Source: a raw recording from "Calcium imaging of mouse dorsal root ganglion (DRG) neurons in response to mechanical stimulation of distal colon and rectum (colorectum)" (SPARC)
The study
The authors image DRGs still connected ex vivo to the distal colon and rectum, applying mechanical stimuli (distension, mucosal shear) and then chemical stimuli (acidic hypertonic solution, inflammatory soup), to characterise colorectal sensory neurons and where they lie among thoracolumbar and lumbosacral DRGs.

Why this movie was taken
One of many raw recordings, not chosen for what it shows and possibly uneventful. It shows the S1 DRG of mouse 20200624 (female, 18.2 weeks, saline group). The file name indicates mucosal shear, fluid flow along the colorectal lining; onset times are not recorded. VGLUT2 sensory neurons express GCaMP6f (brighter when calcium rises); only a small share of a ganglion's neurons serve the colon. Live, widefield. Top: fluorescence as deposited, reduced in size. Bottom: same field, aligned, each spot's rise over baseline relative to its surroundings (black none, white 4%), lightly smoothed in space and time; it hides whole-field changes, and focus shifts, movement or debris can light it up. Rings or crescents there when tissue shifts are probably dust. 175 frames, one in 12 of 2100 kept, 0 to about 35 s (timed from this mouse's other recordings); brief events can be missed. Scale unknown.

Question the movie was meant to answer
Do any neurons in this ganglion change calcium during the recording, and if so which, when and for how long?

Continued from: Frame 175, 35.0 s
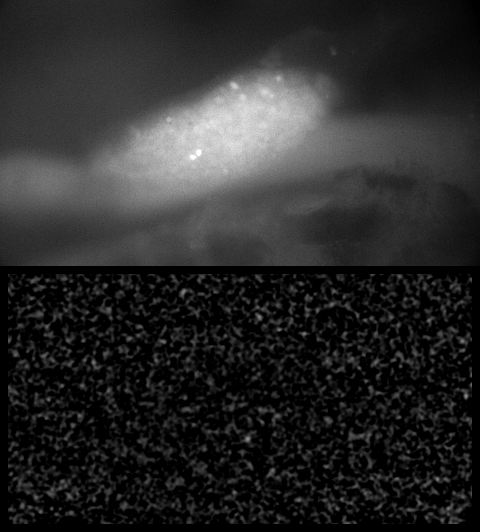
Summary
Sensory neurons in this S1 ganglion send axons to the periphery and spinal cord. Spikes that reach the soma should open calcium channels, brightening GCaMP6f until pumps and internal stores clear the calcium. Most VGLUT2 neurons showed no detectable change, while probably four were intermittently active. The upper-flank neuron was elevated from the start to about 5.5 s with a trough near 2.4 s (a slight focus offset probably adding a little), and from about 18.1 to 26 s. The neuron beside the very bright pair had a one-second event near 4 s, repeated events at 7.6–11.9 s, a three-second group from 13.3 s, a nine-second train at roughly one event per 1–1.5 s from 18.7 to 28.0 s, and one more event at 29.0 s. The lower-margin neuron fired to about 1.4 s, weakly near 6.4 s and most strongly at 7.2–9.3 and 10.1–14.7 s, then gave small rises every few seconds to the end. A fourth, toward the tapered end, fired at about 23.7–26.6 and 26.8–28.0 s, with weak events at 30.4 and 33 s. The staggered timing argues against movement as the main cause.

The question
Yes: probably four neurons changed calcium, for about one to nine seconds at a time. The neuron beside the pair is the clearest case: at 23.9 s its soma stands about 14% above rest in the raw image, where none is obvious at 0.0 or 35.0 s. The 11.5 s frame shows it together with the lower-margin neuron, which occupies the same place as at 0.0 s. The upper-flank neuron shows at 0.0 and 23.9 s; the fourth is only faint at 23.9 s and was clear at 25.7 and 27.2 s. Two broad patches, each near 1%, at about 20 s toward the broader end and at 20–24 s near the lower margin, may be further, deeper neurons. The movie answers which, when and how long partly: sampling, smoothing, the 4% ceiling and blur limit durations and amplitudes, and weak or whole-field changes would be missed. It cannot show a response to shear. The pair's neighbour and the lower-margin neuron are also active in a recording of this ganglion that was probably distension, so their firing is not peculiar to shear; they could answer both stimuli or fire spontaneously.

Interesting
1. Resting brightness did not predict activity. The brightest pair stayed flat, while an inconspicuous neighbour was the most active cell. The pair may be overexpressing GCaMP6f, calcium-loaded or simply unstimulated. I am confident of the contrast, not the cause. Nerve stimulation, then potassium depolarisation, would test whether the pair can respond.

2. The neuron beside the pair seems to work in discrete events: rises within about 0.2–0.4 s, each decaying with a time constant of about 0.5 s, alike after a one-second event and a nine-second train. Its long elevations are therefore probably summed spikes or short bursts rather than sustained depolarisation; in a similar preparation GCaMP6f resolved single spikes at up to 4 Hz (PMC6513768). I am fairly sure of the shape, less so of the spike count. Full-frame-rate traces with intracellular recording would test this.

3. Activity clustered at 18.1–28.0 s, and the pair's neighbour and the fourth neuron peaked within 0.4 s of each other twice before falling silent together. They could share a receptive field or overlap by chance. Coupling through satellite glia is less likely in a mouse this young, since neuron-to-glia dye coupling was absent at 3 months and neuron-to-neuron coupling was not seen at any age (PMC9916822). I have low confidence in any link, because the fourth cell stayed silent during most of the other's events. Repeated timed shear and shuffled-trace correlations could separate these.

